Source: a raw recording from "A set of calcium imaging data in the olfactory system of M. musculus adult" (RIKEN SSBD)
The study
Two-photon GCaMP imaging in living adult mice of sensory neuron cell bodies, their axon terminals in glomeruli, and mitral/tufted cells, comparing activity during nasal airflow and during odors at several dilutions.

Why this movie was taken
It is one trial of a concentration series with amyl acetate, ethyl hexanoate and blanks. The mouse is tracheotomized, with artificial sniffing (one cycle per 0.6 s, inferred). GCaMP3 (brighter when calcium rises) is in mitral/tufted cells, inferred to be dendrites in glomeruli; nothing is labelled in the frames. Odor: ethyl hexanoate 1:300, inferred from the file label. Stimulus times are not recorded; onset at about 55 s is inferred from sampled trials of the series, and the end is unknown. Both panels show the same 509 x 24 µm strip, 0.66 µm per pixel. Top: fluorescence, lightly smoothed. Bottom: dF/F against the mean of 48-53 s, blurred by 4 µm (black no change; red, yellow, white increasing; blue, cyan decreasing). 207 frames, 0.106 s apart, each the mean of 3 scans, cover 48.0-69.8 s of a 73 s recording. No motion or bleaching correction, so shifts or drift can look like signal.

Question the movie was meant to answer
Does fluorescence in this strip change during the trial and, if so, where, when and in which direction, and is any change tied to the sniff cycle?

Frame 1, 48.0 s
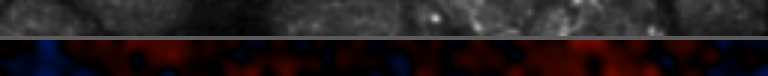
Mitral and tufted cells, the output neurons of the olfactory bulb, are resting here between odor presentations, with artificial sniffs probably still drawing clean air through the nose. Each cell typically sends one apical dendrite into a single glomerulus, where it branches among the axon terminals of sensory neurons that share one odorant receptor. Those terminals release glutamate, the tuft depolarizes, and calcium entering through voltage-gated channels and NMDA receptors brightens GCaMP3. Local interneurons can oppose this by inhibiting both the terminals and the tufts. The finely textured, rounded domains separated by darker gaps fit tufts packed into neighbouring glomeruli, and the few bright spots are probably thick dendrites or strongly expressing processes cut in cross-section.

Ethyl hexanoate should recruit only glomeruli whose receptors bind it at this dilution. In other work, airflow alone also drives many sensory neurons, partly through mechanosensitivity, so the trial asks what odor adds to, or subtracts from, a sniff-driven rhythm.

Calcium is now near its resting level: weak rises and dips are scattered across the strip, with a slightly broader rise over one brightly labelled glomerular region. This frame belongs to the reference period, so such deviations could be spontaneous or sniff-locked activity, noise or small tissue shifts; one frame cannot separate them.

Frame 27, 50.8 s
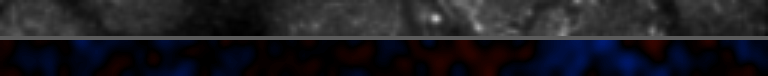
The mitral and tufted tufts stay at rest on average, with no glomerulus holding a rise or a fall, yet calcium in the brightly labelled region already follows a rhythm of about 0.6 s, as one burst of airflow-driven input per sniff would produce. It is high near 48.5, 49.2 and 49.8 s and 5-7% below its mean near 49.5, 50.1 and 50.7 s, so the rise noted in the first frame was one upswing, not the start of a response. In other work, airflow drives sensory neurons to a different extent in different glomeruli (PMC13116878).

The domain at the far end of the strip does the reverse, peaking near 48.9, 49.5 and 50.0 s. Near 50.3-50.4 s the domain beside the wide dark gap also brightened by 6-7% across most of its width while the far end dimmed, and both faded within half a second. Opposite signs argue against a uniform change in illumination. Tufts in one glomerulus share sensory input and are electrically coupled in other work, so they can rise together, though noise or a small focus change could add to such weak signals.

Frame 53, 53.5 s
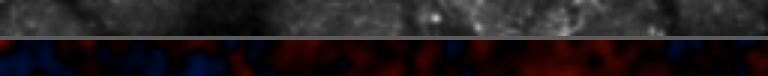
The mitral and tufted tufts show no sustained response, but sniff-timed calcium is clear in two glomerulus-like domains. The brightly labelled region rises near 51.0, 51.5, 52.1, 52.8 and 53.3 s and falls between, swinging by about 5% either side of its mean once per 0.6 s. The domain at the opposite end of the strip peaks near 51.3, 51.9, 52.4 and 53.1 s, almost exactly when the bright region is lowest.

Five successive cycles with a constant period are hard to explain by noise. Airflow-driven input reaching the two glomeruli half a cycle apart, or local inhibition delaying or inverting the response in one of them, could produce the opposition. A tracheotomized mouse breathes independently of the airflow through its nose, so breathing need not share this period, and the bright region shows no clear sideways movement at the rhythm. A small focus change in step with the airflow is still possible. The inferred odor onset has not been reached.

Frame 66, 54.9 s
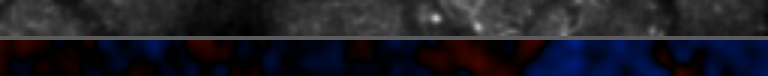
The tufts keep following the sniff rhythm around rest. In the brightly labelled region calcium rose at 53.9 s and again at 54.5 s, one 0.6 s sniff apart, and dipped near 53.7, 54.2 and 54.9 s. The domain on the far side of the wide dark gap rose with it, by about 8% at 53.9 s and 5% at 54.5 s across nearly its full width, while its neighbour at the end of the strip was low. This is a different domain from the one that brightened beside the gap at 50.3 s, where the present rise is only 2-4%.

Airflow activating receptor neurons once per sniff would probably do this, with delay or local inhibition differing between glomeruli. The end domain is less regular: 5-6% up near 54.2 s but hardly raised one sniff later.

The current dip is broad, but its timing fits the rhythm and precedes the inferred onset, so it need not be odor inhibition.

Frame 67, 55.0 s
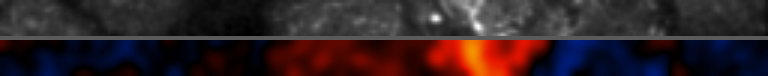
The mitral and tufted tufts have begun to respond strongly in part of the strip, probably to the first sniff carrying ethyl hexanoate. Within about 0.1 s, calcium jumps by about 40% around the bright, thick process and by about 20% in the neuropil beyond it, well past the earlier fluctuations. The broad domain between there and the wide dark gap rises more weakly, by about 9%. Such speed fits receptor-neuron terminals releasing glutamate together and depolarizing many dendrites at once.

The thick process and the nearby compact bright spot both brighten in place, so the spot is probably an active dendrite or cell too and not a passive reference for focus. The large, local rise with no visible shift makes a focus change unlikely. It also arrives close to the next expected sniff-linked peak (about 55.1 s), so odor may be enlarging an airflow-timed input; whether it persists will help decide.

The brightly labelled region now looks like more than one unit: its part farther from the process stays low, as does much of the opposite end. That could be local inhibition, but the dip began before this rise.

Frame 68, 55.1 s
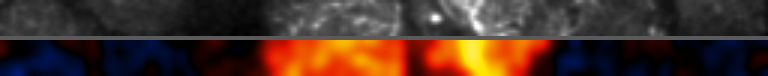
A second glomerulus has joined the response, and its mitral and tufted tufts are catching up with the first. In the domain beside the wide dark gap, calcium climbs within one frame (about 0.1 s) from a weak rise to a strong one across its full width, and its fine dendrites brighten in place. The tuft around the thick process, which led, rises further but by a smaller step. A narrow, nearly unchanged band separates the two, fitting separate glomeruli, each fed by its own receptor type.

The lag of roughly a frame could reflect lower receptor sensitivity, so that sensory neurons reach threshold later in the sniff, or slower local excitation; GCaMP3's own slow rise blurs the true delay.

Both ends of the strip stay near rest, and the dip beyond the process has weakened rather than deepened. That argues against a strip-wide artifact and gives no support yet for odor-evoked inhibition there.

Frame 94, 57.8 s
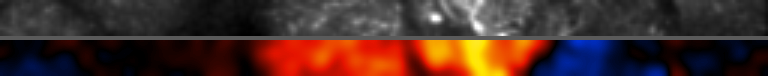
Ethyl hexanoate probably keeps exciting the two glomeruli sniff after sniff, and their mitral and tufted tufts rise once per 0.6 s on top of a sustained elevation. Peaks come near 55.6, 56.3, 56.9 and 57.5 s and troughs near 56.0, 56.6, 57.2 and 57.8 s, in both glomeruli. GCaMP3's slow decay would help keep calcium raised between sniffs.

Their time courses differ. The domain beside the wide dark gap caught up with the first responder within a few frames and peaked at about 110% above rest at 55.6 s, but its sniff peaks shrink steadily, to 96, 85 and 68%, and its latest trough is down to 34%. The tuft around the thick process returns to about 107% at every sniff and to about 70-75% between. Sensory adaptation or feedback inhibition confined to one glomerulus could cause the decline.

Beyond the process, tufts keep the same rhythm but their swings sink: peaks fall from about 4 to 1% above rest and the current trough, 8% below, is the deepest of this interval. In a blank trial of this series the same region rose at these times, so odor-evoked suppression is plausible here, though it is weak and rests on single trials.

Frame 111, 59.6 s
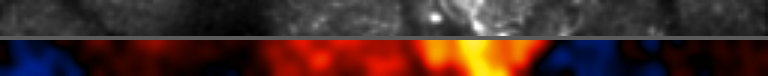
Sniff-timed excitation continues on top of the sustained odor response. Both excited glomeruli rise together at 58.2, 58.8 and 59.3 s and fall between, at 58.5, 59.0 and 59.6 s. These peaks keep the pre-stimulus rhythm, so ethyl hexanoate probably enlarges glutamate release that airflow already timed. Calcium stays raised at every trough, as GCaMP3's slow decay or lasting depolarization would leave it.

The glomeruli diverge further: tufts beside the wide dark gap lose both peak height (about 60 to 46%) and trough height (34 to 22%), while those around the thick process still peak near 104% each time. Receptor adaptation or growing local inhibition limited to one glomerulus could explain this; bleaching alone would hardly spare its neighbour.

Beyond the process, the dips return to near rest at each peak and become shallower, which weakens the case for building odor inhibition. The domain at that end of the strip begins to rise with the sniffs, reaching about 11% at 59.3 s, probably a weak, late-recruited input. The far end instead holds a decrease of about 5% through the sniffs; suppression or drift could cause it.

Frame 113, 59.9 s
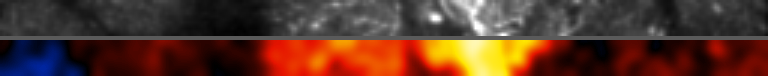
Another sniff has probably just driven both excited glomeruli, so receptor neurons are still delivering strong, timed input about 5 s after the first response. From the trough at 59.6 s, the tuft around the thick process climbs in two similar steps, from 76 to 90 to 106% above rest, while the domain beside the wide dark gap hardly moves at 59.7 s and then steps up from 25 to 39% within one frame. The peak at 59.9 s falls where the preceding peaks predict it. Such an abrupt, shared rise fits sensory terminals releasing glutamate in a synchronized burst.

The earlier start in the process tuft echoes the order at odor onset, but a falling baseline in the other domain would also delay its upturn, so the lead is too small to be secure.

Beyond the process, tufts pass from slightly below rest to about 7% above it in the same sniff, fitting weak airflow-timed excitation better than lasting inhibition. The far end stays low throughout, so the upswing is not strip-wide; suppression or drift there remains unresolved.

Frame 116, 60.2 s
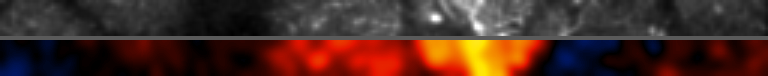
The two excited glomeruli are now between sniffs, and calcium in their mitral and tufted tufts is falling as the glutamate burst presumably ends. Both hold their peak through 60.0 s, then decline over the next two frames, from about 102 to 71% around the thick process and from 43 to 24% in the domain beside the wide dark gap. Around the process this fall is as quick as the preceding rise, so calcium clearance and GCaMP3 unbinding are fast enough to follow single sniffs. Neither glomerulus returns to rest, so the next sniff will probably build on a raised level.

The domain beside the gap drops across its whole width, as expected if all its dendrites lose a common input.

Tufts just beyond the process slip from about 8% above rest to just below it during the same fall, again following the rhythm. The far-end decrease instead shrinks as the excited tufts decline. That opposite timing fits delayed input or sniff-phased inhibition better than slow drift alone, but one cycle cannot settle it.

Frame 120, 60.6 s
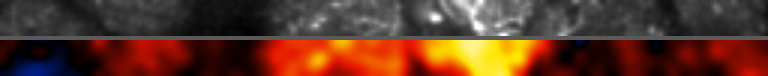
The next sniff has re-excited both glomeruli, its peak near 60.5-60.6 s falling one inferred 0.6 s cycle after that at 59.9 s. The tuft around the thick process has stopped falling by 60.3 s while the domain beside the wide dark gap still declines. Both then climb over two frames and level off. This staggered turn repeats the order at 59.7 s and at odor onset, making a small lead more credible; earlier receptor input or stronger drive could produce it.

Beyond the process, tufts go from below to slightly above rest in step, again favouring weak airflow-timed excitation over sustained inhibition.

Across the gap, the neighbouring domain rises weakly but broadly at 60.6 s, about a frame after the main upswing, possibly late, weak sniff input; one cycle cannot exclude noise or a focus shift. The far-end decrease spreads during the trough and early upswing, then shrinks near the peak, so my earlier suggestion of opposite timing to the excited tufts does not hold in this cycle.

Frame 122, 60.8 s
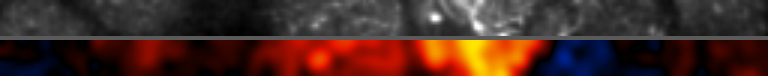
Both excited glomeruli enter the falling phase of the sniff cycle again, probably because the sensory neurons' glutamate burst has ended and calcium is being cleared. Calcium drops through both intermediate steps, and the low at 60.8 s fits the cycle set by the troughs at 59.6 and 60.2 s. Both stay above rest.

The fall is uneven within each glomerulus. The thick process and the bright dendrite in the domain beside the wide dark gap keep more of their signal than the fine neuropil around them. Thick dendrites have less membrane per volume, so they may clear calcium more slowly; surrounding neuropil that mixes active and inactive dendrites could also explain it.

Beyond the process, tufts slip within two frames from near rest to a broad dip. Its return on schedule again fits loss of airflow-timed excitation, though sniff-phased inhibition or a focus shift could deepen it. Across the gap, the weak rise lingers at 60.7 s, then shrinks, so it was not one-frame noise. The far-end decrease weakens during this fall, as in the previous one.

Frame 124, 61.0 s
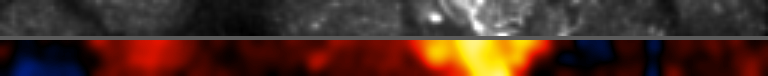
The next sniff is probably re-exciting the tuft around the thick process while mitral and tufted tufts beside the wide dark gap are still losing calcium. The leading tuft climbs from 66 to 80% at 60.9 s and 91% at 61.0 s, whereas the gap-side domain falls through both frames, from 22 to 11%. In the two previous sniffs it had turned upward within about a frame of its neighbour. Its upturn is therefore either unusually late or missing, as it would be if its sensory drive had become too weak to outpace calcium clearance. Its bright dendrite has dimmed nearly to its neuropil's level, fitting the slower clearance suggested earlier.

Across the gap, the neighbouring domain rises broadly alongside the leading tuft, to about 18%, so its activity is not simply the late input I suggested at 60.6 s. The adjoining far end is slightly low again as it rises; lateral inhibition, a different sniff phase or movement could explain this. Beyond the process, the dip lingers one frame, then shrinks on schedule.

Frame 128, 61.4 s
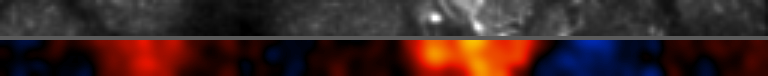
The sniff at about 61.1 s re-excites the tuft around the thick process, but the mitral and tufted tufts beside the wide dark gap miss it. The leading tuft peaks near 97% about one sniff after 60.5 s, then falls quickly to about 53% by 61.4 s, below any of its earlier troughs. The gap-side domain drains steadily from 11% to near rest with no upswing. Its drive has probably dropped below what calcium needs to rise, through receptor adaptation, local inhibition or clearing of odor after its unrecorded end.

Across the gap, the neighbouring domain climbs to about 26% near 61.2 s and stays near 20% while the leading tuft falls, fitting slower or longer-lasting input. The far-end decrease is largest at 61.1-61.2 s, then shrinks.

Beyond the process, tufts rise about 3% above rest at the peak, then dip to about 6% below it by 61.4 s. The timing follows the rhythm, and the depth is like that of earlier troughs, so it needs no added inhibition.

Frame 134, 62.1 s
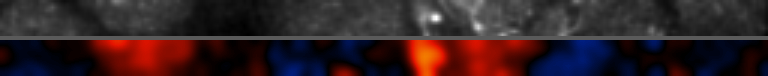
The odor drive is probably fading in the tuft around the thick process too. Its mitral and tufted dendrites lose calcium to about 44% above rest at 61.5 s, hold there through 61.8 s, when a sniff peak is due, and fall to 21% by 62.1 s. A sniff that only pauses the decline suggests glutamate release barely matching calcium clearance, through odor removal, adaptation or inhibition.

Against this general decline, a narrow labelled structure switches to a rise of its own. It lies beside the compact bright spot, at the border between the two responding glomeruli, and its calcium climbs steadily from about 29 to 42% between 61.4 and 62.1 s. About 8 µm wide with a tapering tail, it is probably a juxtaglomerular cell body, such as an external tufted cell, or a thick dendrite.

The domain beside the wide dark gap stays near rest. Airflow evidently still reaches the nose, because tufts beyond the process rise slightly above rest at 61.7-61.8 s and dip on schedule.

Across the gap, the neighbouring domain climbs further, to about 31% near 61.8 s, then falls, so its late response also looks sniff-modulated. The far-end decrease deepens during this rise and shrinks afterward, fitting lateral inhibition or an opposite sniff phase.

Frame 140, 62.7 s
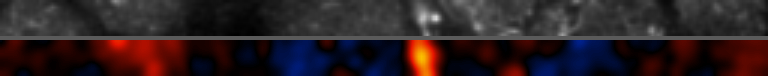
The odor response has nearly ended in the tuft around the thick process, although airflow probably still drives sniffs. Its mitral and tufted dendrites only pause near 18% above rest at 62.3-62.4 s, when a sniff is due, then fall to near rest by 62.7 s. Tufts beyond the process rise slightly above rest from 62.2 to 62.4 s, then dip from 62.5 s. Sniff-timed input therefore seems to outlast the odor-enhanced drive, probably through odor removal, adaptation or inhibition.

The narrow structure beside the compact bright spot keeps gaining calcium, from 42 to about 50%, while the spot dims with the rest of the tuft. The same structure also brightened late in the 1:100 trial of this odor and in an amyl acetate trial, but not in a blank, and the field has barely shifted. Delayed activity in one juxtaglomerular cell or dendrite therefore explains it better than tissue movement.

The domain beside the wide dark gap misses this sniff and sits slightly below rest; after-inhibition, drift or bleaching could explain that. Across the gap, the neighbouring domain peaks modestly near 62.4 s, then declines but stays raised, again fitting slower, sniff-modulated input. The far-end decrease vanishes as that peak passes.

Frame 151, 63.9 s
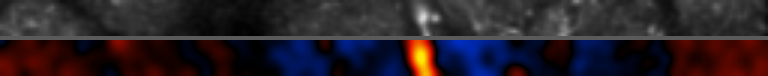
Ethyl hexanoate's excitation is over in the two main glomeruli, yet sniff-timed activity continues elsewhere. Mitral and tufted tufts in the brightly labelled region beyond the process rise to 10-12% at 62.9 and 63.5 s and fall near 63.2 and 63.9 s, keeping the 0.6 s rhythm. The domain at that end of the strip rises with them, to about 18% at 63.5 s. Airflow therefore probably still drives their receptor neurons, perhaps released from inhibition.

The thick process and the neuropil around it sink progressively to about 12% below rest, and the domain beside the wide dark gap stays 4-6% below it, neither following the sniffs strongly. After-inhibition, sensory after-depression or bleaching could explain both.

The narrow structure beside the compact bright spot, separate from the thick process, stays at 53-58% with almost no sniff modulation. Such a steady level suggests prolonged firing or calcium entry in one cell or dendrite that no longer depends on each sniff's input.

Across the gap, the neighbouring domain peaks sharply at 62.9 s, declines, pauses at 63.5 s and nears rest by 63.9 s, as a fading sniff-modulated input would. The far end is lowest near those two sniffs and highest between them, at 63.2 and 63.8 s, so its opposite phase is back.

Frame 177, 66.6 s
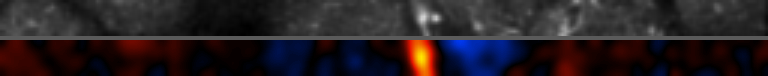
Airflow probably still paces mitral and tufted tufts, which return to their pre-odor pattern of glomeruli active at different sniff phases. The brightly labelled region peaks near 64.1, 64.7, 65.4, 65.9 and 66.5 s, once per 0.6 s. The far-end domain peaks in between, near 64.4, 65.0, 65.6 and 66.2 s, as before odor, but from a mean level about 8% above rest and reaching 16% at 65.0 s. Delayed input or sniff-phased inhibition could produce the opposition; a small focus change could contribute.

Across the gap, the neighbouring domain rises again to about 13% at 64.1-64.2 s and 12% at 64.7 s, then less, so its low at 63.9 s was a trough rather than the end of its input. The domain at the bright-region end declines from about 13% at 64.1 s to near rest by 66.6 s, as its late response ends.

The former responders show no renewed excitation, and the thick process remains about 10-14% below rest. The narrow structure beside the compact bright spot holds near 58% regardless of sniff phase and only begins to fall at the end of this interval. A sustained calcium plateau in one juxtaglomerular cell or dendrite fits this best.

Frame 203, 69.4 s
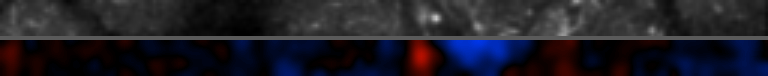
Odor-driven excitation stays absent, while airflow probably still paces the mitral and tufted tufts. The brightly labelled region peaks near 67.1, 67.7, 68.3 and 69.0 s and the far-end domain between them, near 66.8, 67.4, 68.0, 68.6 and 69.2 s, so the opposite-phase relation from before odor persists.

The narrow structure beside the compact bright spot loses its plateau, falling from about 53 to 15% above rest over nearly 3 s without marked sniff steps, while the spot stays distinct. The decline is far slower than the sniff-to-sniff falls of the excited tufts, so prolonged activity is probably winding down in that cell or dendrite, with calcium clearance following.

The thick process stays about 13% below rest and does not recover. A similar undershoot followed the response to the 1:8100 dilution but did not appear in a blank, which favours after-suppression of this glomerulus over bleaching, although slow drift may contribute.

Beside the wide dark gap, the former responder stays slightly below rest. Across the gap, the slow responder settles near rest, consistent with its late input ending.

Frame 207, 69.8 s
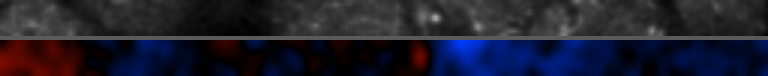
Airflow probably still drives the mitral and tufted tufts in different glomeruli at different sniff phases, with no odor excitation left. In the brightly labelled region, calcium rises to about 5% at 69.5 s, lingers at 69.6 s and drops below rest by 69.8 s, near where the 0.6 s rhythm predicts a peak and then a trough. The far-end domain stays near rest during that rise, then brightens across its width at 69.7-69.8 s. Delayed sensory input or local inhibition could offset them. Labelled processes change brightness without visibly moving, but a small focus change remains possible.

Tufts beside the wide dark gap show only a patchy rise of 1-2% at 69.6-69.7 s, too weak to call recovered sniff input. The decrease at the thick process persists near 13%, and the narrow structure beside the compact spot is almost back to rest.

Overall, ethyl hexanoate probably enlarged sniff-timed excitation in two glomeruli for about 6-7 s, with a slower, weaker rise across the gap and a delayed, unrhythmic plateau in one narrow structure between the two. The undershoot that followed in the thick-process glomerulus is probably after-suppression; odor inhibition elsewhere remains unproven.

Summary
Mitral and tufted cells receive glutamate from olfactory sensory neurons in glomeruli, each served by one receptor type, and their dendritic calcium reports that input. From 48 to 54.9 s the tufts fluctuated by a few percent around rest on a regular 0.6 s rhythm, probably because airflow alone drives receptor neurons. At 55.0 s calcium jumped in the tuft around the thick process, and by 55.1 s in the domain beside the wide dark gap, probably with the first sniff carrying ethyl hexanoate. Both stayed raised, with a peak at every sniff. The process tuft kept returning to about 100% above rest, whereas the gap-side glomerulus declined from about 110 to 40% and missed the sniff at 61.1 s; the process tuft neared rest by 62.7 s and then undershot by about 13%. Across the gap, a third domain rose from about 60.6 s, reached about 31% near 61.8 s, and faded slowly. One narrow structure between the two main glomeruli climbed to a plateau near 58% from 61.5 to 66.5 s, without sniff rhythm, and faded by the end. Weak rhythmic activity in other glomeruli continued to 69.8 s.

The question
Yes. Two neighbouring glomeruli brighten abruptly at 55.0-55.1 s and stay raised for about 6-7 s, while both ends of the strip remain near rest (55.1 s), so this is not a strip-wide artifact. A third domain rises later and more weakly, and the domain at the bright-region end reaches about 18% at 63.5 s. A blank trial from the same series shows no comparable rise (sniff-averaged changes within about 11%), so odor is the probable cause, although stimulus times were not recorded. Sniff coupling is strong: most domains oscillate near 1.67 cycles per second before odor, and the two main glomeruli do so at every sniff during it. The bright region and the far end run in opposite phase before and after odor, and also in the blank. No clear sideways movement keeps this rhythm in the bright region, but there is no airflow trace and focus changes cannot be excluded. Decreases are weaker evidence. The undershoot at the thick process also follows the 1:8100 dilution but not the blank, so it is probably after-suppression rather than bleaching; the small dips beyond the process during odor remain uncertain.

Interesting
1. The gap-side glomerulus equalled its neighbour at first, then lost its sniff peaks. In single companion trials it barely responded at 1:8100 (about 10%) and started strongly at 1:100 but collapsed within about 1.5 s, while the process glomerulus kept firing. Stronger odor therefore seems to shorten its response. Lower affinity plus sensory adaptation or block at high concentration, or stronger inhibition, could do this; glutamate imaging elsewhere shows adaptation growing with concentration in some glomeruli (PMC8059884). The difference is clear, the cause uncertain. Repeats with terminal imaging and GABA-B blockade would help.

2. The domain across the gap rose as the main responders declined and outlasted them. It peaked near 61.8 s at all three dilutions examined, but at 1:8100 it was already rising from about 56 s, during the main response. That suggests an input suppressed at higher concentrations and released near odor offset. Confidence is high that it is odor-linked, low on mechanism. Varying odor duration with a recorded valve signal would show whether it follows offset.

3. The narrow structure between the two glomeruli built up late, ignored the sniffs and outlasted the odor response by several seconds. It did so earlier and more strongly at 1:100 and also with amyl acetate, but not in the blank, so it is probably one juxtaglomerular cell or dendrite with prolonged activity. Some juxtaglomerular neurons respond to odor offset (PMC3578271), but the rise during the 1:100 response suggests slow build-up instead. Confidence is moderate that it is neural. Volume imaging with a calcium-insensitive reference dye would identify the cell and exclude movement.

